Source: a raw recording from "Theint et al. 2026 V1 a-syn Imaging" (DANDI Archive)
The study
Lewy body dementias involve alpha-synuclein aggregates in cortical neurons and impaired visual perception. Thy1-jRGECO1a mice were injected in primary visual cortex (V1) with alpha-synuclein pre-formed fibrils, which seed aggregates, or a control solution, then imaged awake through a cranial window over the following months.

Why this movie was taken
One of many recordings of spontaneous and visually evoked activity; not chosen for what it shows, so it may be uneventful. Mouse 301, awake, head-fixed, 1 month after injection; fibrils or control is not stated. Two-photon imaging of upper-layer V1. jRGECO1a (red indicator, shown in gray) brightens when neurons and their processes fire; it does not report aggregates. Left: fluorescence. Right: dF/F against each pixel's 30th percentile in this clip, black 0%, white +67%; faint flickering grain is photon noise. By protocol, gratings drifting in one of 8 directions were shown to the opposite eye for 1 s, with 3 s of gray screen between; onsets and directions are not in the file. The clip is an excerpt, 0 to 59.6 s, 150 frames, 0.4 s apart (4 raw frames averaged at 10 Hz). Pixels 1.1 µm. Rigidly aligned; motion in depth remains; bleaching uncorrected.

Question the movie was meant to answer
Which neurons or processes change in fluorescence while gratings are shown, when, and how strongly?

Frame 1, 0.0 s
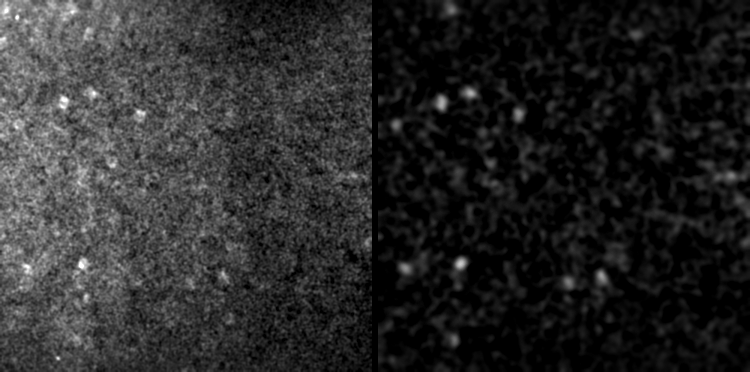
This is upper-layer V1 of an awake mouse, where excitatory, mostly pyramidal, neurons expressing jRGECO1a lie among a dense neuropil of dendrites and axons. When a neuron fires, calcium enters through voltage-gated channels and the indicator brightens; in Thy1-jRGECO1a mice the V1 signal falls by half within about 0.11–0.18 s of the last response peak [PMC6181368], so each 0.4 s frame blurs spikes into a burst-level signal and most of a response can clear within one frame. Visual input reaches these cells through thalamus and layer 4, and in mouse V1 many prefer particular grating directions, while running and arousal also change their firing. Drifting gratings therefore test which cells respond and how reliably, and the wider study asks whether seeded alpha-synuclein aggregates alter that; this clip shows calcium alone.

As the clip opens, activity is sparse. About ten compact sites, roughly 10–15 µm across, stand above their own baselines, the strongest probably by about half. Their size suits small cell bodies, although thick dendrites cut in cross-section could look similar. A faint streak among the less active cells may be a process. Most of the surrounding tissue stays near baseline, so this is not a population-wide event. Whether these cells are answering a grating or firing spontaneously cannot be told from one frame.

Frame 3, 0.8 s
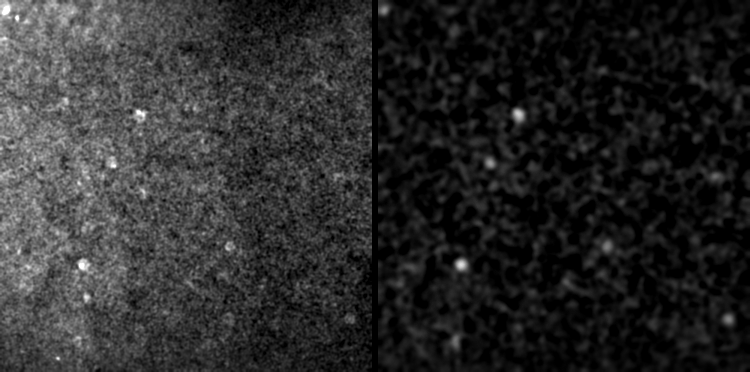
Activity is passing from one small set of neurons to another while a few cells stay active. The neighbouring pair among the better-labelled cells fades in turn, one by 0.4 s and the other by 0.8 s, and two cells in the lower part of the field are back near baseline by 0.4 s. These falls fit firing that stopped and calcium then being pumped out and buffered. Two other cells stay bright throughout, one of them strengthening. Because the indicator should decay noticeably over 0.8 s, they probably kept firing.

A cell between those two rises by 0.4 s and holds, and two more brighten by 0.8 s. These late ones look faintly ring-like in raw fluorescence, as somata do when the indicator is excluded from the nucleus, which supports the cell-body reading. Movement in depth could also swap cells in and out of focus, especially where several vanish together. The mixed timing favours separate responses, but does not tie them to a grating.

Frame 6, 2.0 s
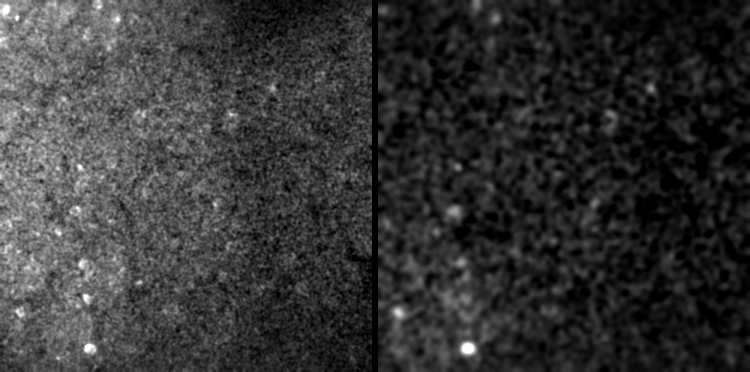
The active set almost completely turns over as activity lifts across the whole patch. The three neurons still firing at 0.8 s wind down on separate schedules: the uppermost dips at 1.2 s, partly recovers at 1.6 s and is weak by 2.0 s; the middle one holds through 1.2 s, then falls; the lower one fades from 1.6 s and leaves a remnant. The two late ring-like cells are already near baseline at 1.2 s, so their responses were brief.

The neuropil brightens broadly at 1.6 and 2.0 s, to about 7% above baseline across the field, most strongly toward the lower left. By 2.0 s a neuron near the lower edge has jumped from near baseline to roughly two-thirds or more above it within one frame, probably a burst of spikes. Another cell nearby and one farther up brighten less.

Neuropil sums many dendrites and axons, and in mouse V1 it responds strongly to moving gratings [PMC5519560], so a field-wide lift with abrupt new somatic firing could mark a grating. One such event cannot separate that from arousal or movement in depth.

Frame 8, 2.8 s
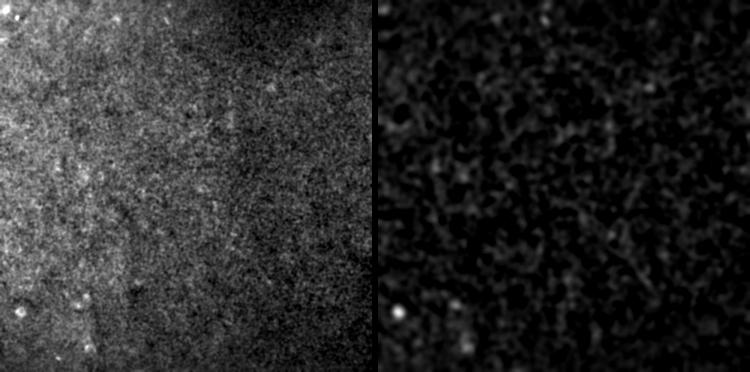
The cluster of activity near the lower edge is winding down, but one neuron in it stays strong. The cell that jumped at 2.0 s falls clearly by 2.4 s and leaves a weak remnant at 2.8 s, which fits a burst followed by calcium clearance. Its dimmer neighbour, near the lower-left corner, strengthens a little over the same frames and becomes the strongest cell. Because the indicator clears quickly, a signal held for three frames means that this neuron probably kept firing. It looks ring-like in raw fluorescence at 2.8 s, supporting a cell body. A small site beside the fading cell also brightens by 2.8 s.

The diffuse lift in the surrounding tissue is much weaker by 2.4 s and gone by 2.8 s, as brief shared input would produce; together the lift and the corner cell's response last about 1 s, the length of a grating. Several cells above the cluster also vanish in that step, but clearance is fast enough to explain it without movement in depth. With no grating onset known, a visual response remains only possible.

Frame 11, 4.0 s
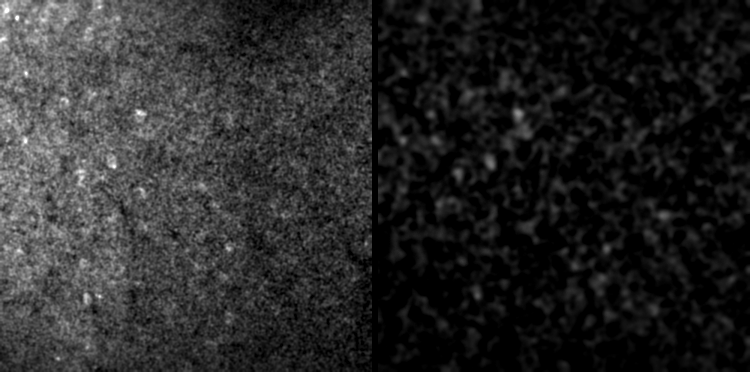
A new, scattered set of neurons lights up at 3.2 s, then most of it fades by 4.0 s. About half a dozen sites brighten together, several ring-like in raw fluorescence as somata would be, and the lower-edge neuron brightens modestly again. The strongest cell from 2.8 s drops to about a third of its signal, and is near baseline by 3.6 s. One central cell stays bright through 3.6 s, and one to its right dims stepwise, as declining firing would produce. Another cell above the central one rises only at 3.6 s and is weaker by 4.0 s, when a different ring-like cell nearby appears.

The corner cell's fall suits calcium clearance after firing stopped: in Thy1-jRGECO1a mice the signal halves in under 0.2 s [PMC6181368], so even a one-frame collapse needs no movement in depth. One 3.2 s cell drops sharply and then faintly recovers, probably through renewed firing. The onset clusters at 2.0 and 3.2 s are too close to be two grating onsets; if the first marked a grating, the second follows just after its end, so an offset response or spontaneous firing are both possible.

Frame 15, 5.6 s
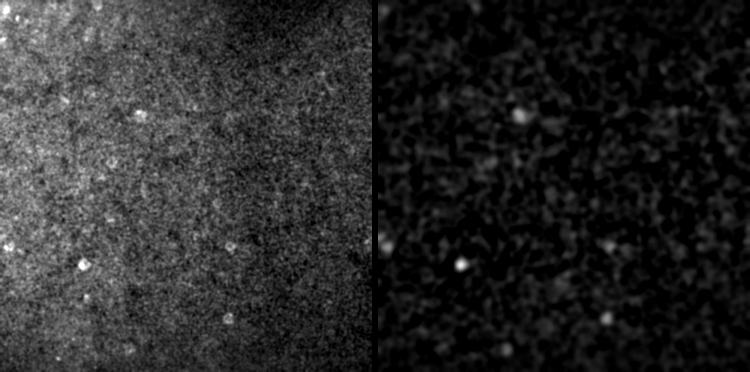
After a quiet moment at 4.4 s, several neurons become active at 4.8 s and then follow different courses. The lower-left neuron climbs at every step from faint at 4.4 s to the strongest in the field at 5.6 s, which suggests repeated spiking outpacing calcium clearance. The central neuron that was weak at 4.0 s brightens at 4.8 s and holds through 5.2 s, but is weak by 5.6 s, as the upper neuron strengthens. A lower-right neuron rises to a clear signal by 5.2 s and keeps it; its ring-like outline supports a soma.

The cell just below the central one and an elongated site, perhaps an obliquely cut process, are clear only at 4.8 s. Such brief signals suit short bursts and fast clearance, and the faint ring left by the central cell at 5.6 s shows that its soma is still in the plane. No broad neuropil lift accompanies these onsets. If the lift near 2.0 s marked a grating, this activity falls in the gray screen that followed, so spontaneous or state-related firing is the simpler reading.

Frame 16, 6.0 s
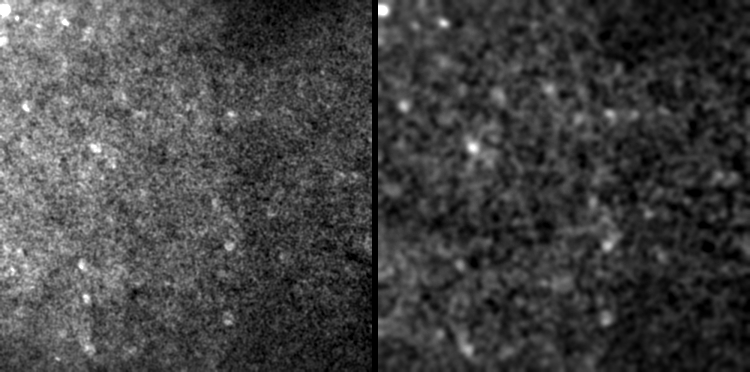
A patch-wide response begins: neuropil brightens across the field in one 0.4 s step, from about 3% to 12% above baseline, as one set of neurons replaces another. A compact cell left of centre jumps to over half above its baseline, with several weaker cells and bright spots in the upper-left corner. Meanwhile the strongest neuron at 5.6 s falls to less than half its signal above the surrounding tissue, and the upper neuron fades.

These falls are no faster than this indicator's clearance once firing stops, so they need no change of plane; the fine pattern of the tissue also stays as it was, although a small depth shift cannot be excluded. The lower-left neuron's earlier climb therefore still reads as repeated spiking, now ended, perhaps by inhibition.

The lift comes 4.0 s after the one at 2.0 s, the interval between gratings, so a grating is now a good explanation. Well-labelled tissue gains about three times as much as dim tissue, unlike display light, which should add evenly. Running or arousal could contribute, but one interval cannot exclude them.

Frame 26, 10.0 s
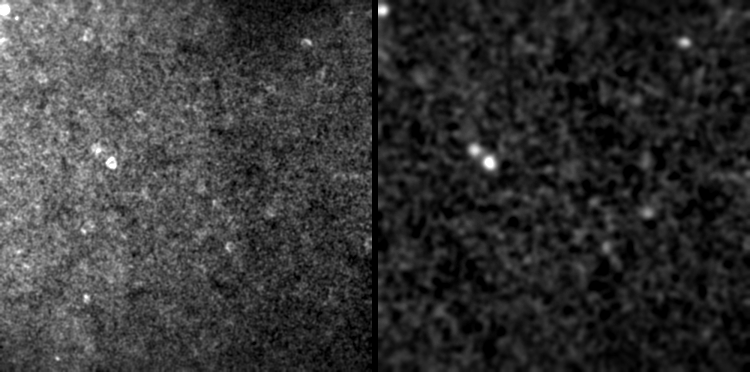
Activity drops to a quiet stretch and then returns with a third patch-wide lift and strong firing in two neighbouring neurons. The broad neuropil lift has gone by 6.8 s, but the left-of-centre cell stays bright, alongside a few other sites and the lower-left corner neuron that was strong at 2.0–2.8 s. By 7.2 s nearly all have fallen close to baseline, as calcium clears. One lower neuron stays weakly active and strengthens at 8.8–9.2 s, an upper neuron peaks briefly at 8.8 s, and another upper neuron is strong only at 9.6 s.

At 10.0 s the left-of-centre cell brightens again with an even stronger ring-like soma beside it, an upper-right cell joins, and the upper neuron falls. Neuropil rises across the field in the same step, less than at 6.0 s. Lifts at 2.0, 6.0 and 10.0 s match the 4 s grating cycle, so stimulus timing is now the best explanation. The corner neuron, strong after the first two, is nearly silent this time, and the strong soma was not active then, as direction preference would produce. The fine tissue pattern changes more than usual here, so slight movement may add to it.

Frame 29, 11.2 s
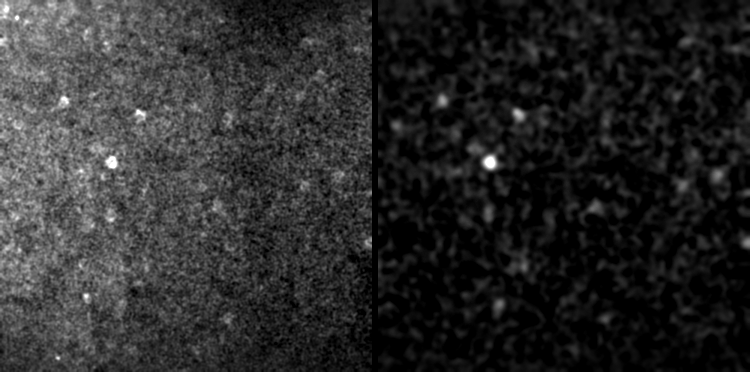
The strong soma from 10.0 s quietens and then fires again, this time largely without its neighbour. By 10.4 s it has dropped to a weak but still recognisable ring and its partner has almost gone. The persisting ring suggests that calcium clearance explains at least part of the fall, while the upper-right cell stays bright and fades one frame later. At 10.8 s the field is nearly silent.

At 11.2 s the soma returns at full strength in one step, with two cells above it and several fainter ones to the right, while the partner barely rises. This unequal return favours separate firing over the pair simply moving back into focus. However, the soma now looks filled rather than ring-like, so a slightly different depth, perhaps clipping its nucleus, may contribute. The second onset comes too soon for another grating; a response to grating offset, spontaneous firing or movement all remain possible.

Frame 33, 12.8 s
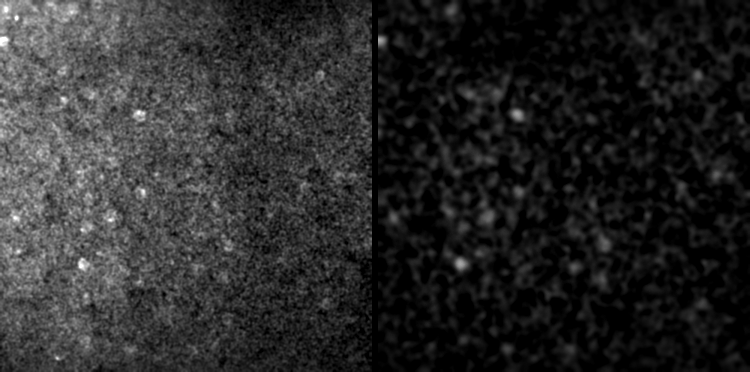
Firing passes from the strong soma to the two cells above it, then to more distant neurons, as overall activity declines. The soma weakens at 11.6 and 12.0 s and is near baseline by 12.4 s. It looks ring-like again as it dims, so declining firing followed by calcium clearance is a good explanation. The two upper cells strengthen sharply at 11.6 s, stay bright through 12.0 s, then drop; the right-hand one keeps a ring-like remnant at 12.8 s.

The lower neuron that was active near 9 s peaks again at 11.6 s and stays weakly visible. An upper-right neuron, partly active from 11.6 s, peaks at 12.4 s, and a lower-left neuron rises at 12.0–12.4 s and holds. Such staggered courses favour separate firing over one shift in focus. No broad lift or shared onset accompanies them, and counting from the lifts at 2.0, 6.0 and 10.0 s these frames fall in the gray screen after a grating. The lower-left neuron also climbed in the second half of the previous gray interval but one, before 6.0 s, so part of this firing may follow the gray screen rather than the grating.

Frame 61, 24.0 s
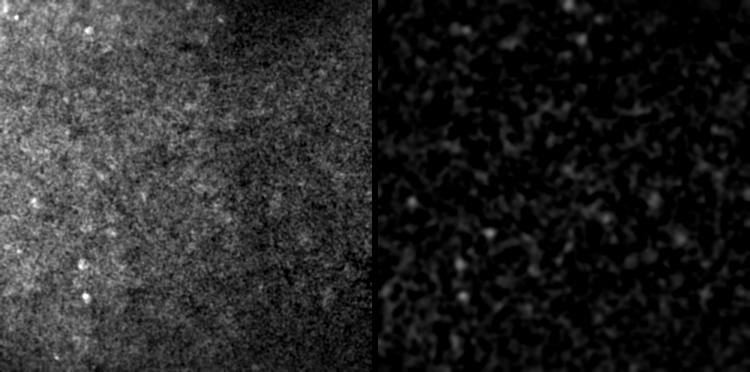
Three more patch-wide lifts pass at 14.0, 18.0 and 22.0 s, keeping the 4 s grating rhythm, and each brings its own neurons. The lower-left corner neuron responds at 14.4–14.8 s. At 18.0–18.8 s it responds again with the lower-edge neuron, the same two that led at 2.0 s. At 22.0 s the left-of-centre cell and an upper-left neuron lead, as at 6.0–6.4 s, with several others; this lift lasts through 22.8 s. Returning sets after 16 s, four presentations, suggest repeated or opposite directions, though the order is unknown.

The lower-left neuron does the reverse. It is active at 16.8–17.6 s and again from 20.0 to 21.6 s, and falls away at 18.0 and 22.0 s as it did at 6.0 s. The tissue pattern is preserved and a neighbouring cell rises as it falls, so gratings probably silence it, perhaps through inhibition.

Not all firing follows the lifts: a lower-right neuron is strong at 16.8–17.2 s, several cells brighten together at 20.4 s, and the upper-left neuron dips at 22.8 s but rebrightens at 23.2 s. By 24.0 s only a few faint sites persist.

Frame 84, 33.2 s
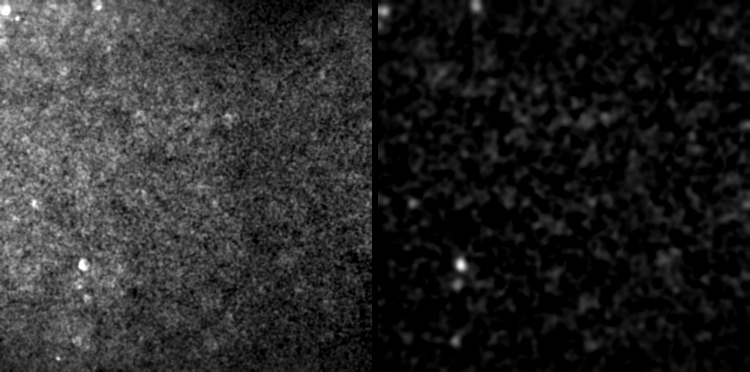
Two further patch-wide lifts, at 26.0 and 30.0 s, continue the 4 s rhythm, and one lower-left neuron keeps firing between them. It is strong at 24.4 s and active to 26.0 s, strong again at 28.8–29.6 s, and again at 32.8–33.2 s. It collapses after the 26.0 and 30.0 s lifts begin, as it did at 6.0, 18.0 and 22.0 s, which strengthens the case that gratings suppress it. A cell just above it is briefly the strongest in the field at 24.8–25.2 s.

The 26.0–26.4 s lift is among the largest so far, about 11% across the field. A central cell and the left-of-centre cell respond, but the neighbouring soma that dominated at 10.0 s barely rises and the corner neuron is nearly silent. After a quiet stretch at 27.2–28.0 s, the corner neuron answers again at 30.0–30.8 s. Such different responses to successive presentations fit direction or orientation preference.

In the following gray interval a scattered upper group brightens at 31.2 s, a left-hand site peaks at 31.6 s, and an upper-central cell peaks at 32.0 s. These staggered peaks favour separate firing, unrelated to a new onset.

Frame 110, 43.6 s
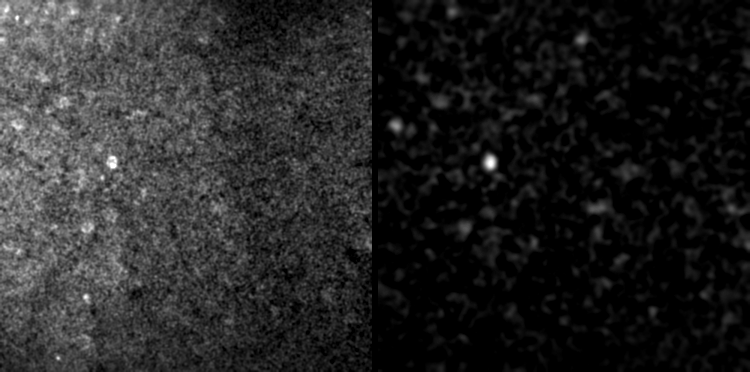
Three patch-wide lifts, at 34.0, 38.0 and 42.0 s, extend the 4 s rhythm, and the patch now repeats earlier responses. At 34.0–34.8 s the corner neuron leads, with a modest response at the lower edge. At 38.0–38.8 s the upper-left and left-of-centre cells return strongly, as at 6.0 and 22.0 s, with both lower neurons. At 42.0 s the left-of-centre pair fires as at 10.0 s, and the upper-right cell again peaks one frame later. That match comes 32 s, or eight presentations, later, as expected if eight directions repeat in a fixed order. The dominant soma was weak at 26.0 s, four presentations from either, so it may prefer one direction rather than one orientation.

Within the pair, both cells dim at 42.4 s, but by 43.2 s the dominant soma is strong again while its partner fades, as it did 1.2 s after the earlier onset. A response to grating offset, or to the passage of the drifting bars, could produce this second peak.

Between lifts, a cell above the lower-left neuron peaks at 37.2 and 39.6 s. The lower-left neuron returns modestly at 40.0 s and the group declines at staggered times, while an elongated site above it strengthens at 41.2–41.6 s.

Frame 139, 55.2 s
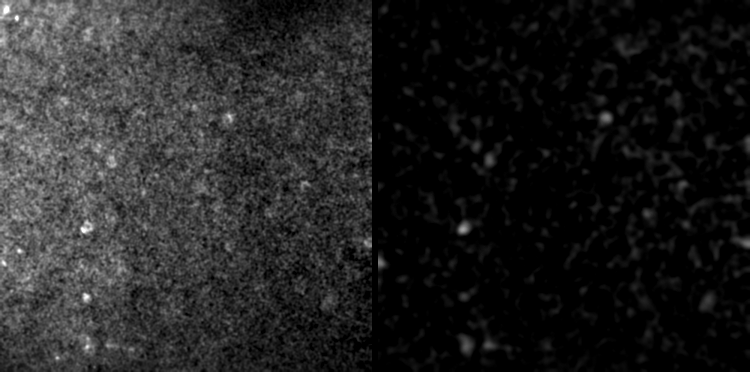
The neuron left of centre quietens, and the next three presentations recruit neurons already seen at the matching places in the sequence. The corner neuron answers at 46.4 s; neuropil has already risen from 44.8 s, so no separate lift marks that onset. At 50.0–50.8 s the lower-edge neuron and corner neuron fire together, as at 2.0 and 18.0 s. At 54.0 s neuropil lifts and the upper-left cell, left-of-centre cell and a central-right cell appear at once, as at 6.0, 22.0 and 38.0 s; a lower-edge site beside the earlier one follows at 54.4–54.8 s. This consistency makes a stimulus-driven change in firing a better explanation than movement in depth.

Other firing lies between these responses. Upper-right cells brighten at 44.8–45.6 s, and the lower-left neuron is active at 45.6, 49.6 and 53.6 s, each time falling at the next onset. A different left-hand cell, active by 51.2 s, peaks at 52.0 s and declines through 53.6 s, probably through slowing firing, since the indicator alone would clear sooner.

At 55.2 s the lift has gone, the neuron from 43.6 s persists as a faint ring, and a ring-like cell below it is now the strongest.

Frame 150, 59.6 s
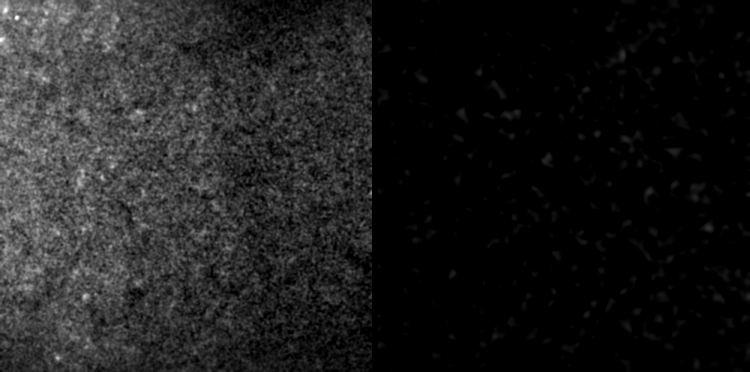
The patch gives one more weak, stimulus-timed response and ends almost silent. Between 55.2 and 56.0 s an upper neuron strengthens while the lower-left ring-like cell weakens but stays visible, which favours separate firing. A slight neuropil lift and two newly visible lower cells at 56.0 s fall midway through the cycle, so not every lift follows a grating. By 56.8 s nearly all have faded.

At 57.6 s an upper-central neuron and a few scattered sites are bright. At 58.0 s that neuron falls and neuropil lifts again, on the 4 s rhythm; its signal could clear within one frame, so no refocusing is needed. This neuron, like the lower-left one, has repeatedly faded at the lifts. The left-of-centre cell responds modestly at 58.0–58.4 s, as at 10.0, 26.0 and 42.0 s, but its neighbour, which dominated at 10.0 and 42.0 s, stays quiet, as it largely did at 26.0 s. The corner neuron is silent again, as on those three presentations. A lower-edge site follows at 58.8 s.

At 59.6 s most cells have faded and overall fluorescence is at its lowest, probably reflecting quiet, although a different plane is possible.

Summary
V1 excitatory neurons fire when visual input, local circuits and arousal depolarise them; calcium entry brightens jRGECO1a, which clears quickly in these mice (half-decay about 0.11–0.18 s [PMC6181368]). Activity in this patch follows a 4 s clock. From about 2 s, neuropil rises near every fourth second (2, 6, 10 … 58 s; at 46 s it was already raised), by up to 9% of total brightness, and a few neurons fire with it. The same neurons return in order: the active set best matches the set 32 s, or eight presentations, earlier, and partly the set at 16 s. Spontaneous activity from the same mouse shows neither the 4 s rhythm nor this repeat; another mouse viewing gratings shows both. Between these responses other neurons fire at varied times. The field was almost silent at 59.6 s.

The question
Largely answered: which neurons and when, by inference from the rhythm. The lower-left corner neuron rises by about 40–60% for roughly 1.2 s on most presentations but is nearly silent at 10, 26, 42 and 58 s. The lower-edge neuron reaches about 65% at 2, 18 and 50 s, less at 34 and 38 s. An upper-left neuron prefers 6, 22, 38 and 54 s (54–64% at peak); the left-of-centre cell responds at those times and at the next onset. Its neighbour exceeds 60% only at 10 and 42 s. Two neurons do the opposite: a lower-left and an upper-central cell fade around all 15 onsets. Stimulus identity is not in the file, so preferred directions cannot be named, and brightest peaks reach the display limit.

Depth movement is not needed for most exchanges: clearance is fast enough, tissue texture changes no more at onsets than elsewhere on average, and a cell about 40 µm from the lower-left neuron does not fall with it. Small shifts, especially near 10 s, remain possible. Display light is unlikely, since well-labelled tissue gains two to three times as much as dim tissue.

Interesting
If the eight directions ran in a fixed order of 45° steps, repeats at 16 s would be opposite directions of one orientation. The corner, upper-left and left-of-centre neurons would then be orientation-tuned, and the strong soma, active at 10 and 42 s but not clearly at 26 or 58 s, direction-selective. I am confident of the repeats, less so of the order; the stimulus log would settle it.

That soma peaks at onset and again 1.2 s later on both passes. This could be an offset response or modulation by the drifting bars; changing grating duration and speed would separate them.

The lower-left neuron fires mostly late in the gray screen and falls around every onset. Gratings probably suppress it through local inhibition, though firing tied to gray-screen state is possible; recording interneurons, running and pupil would test this.

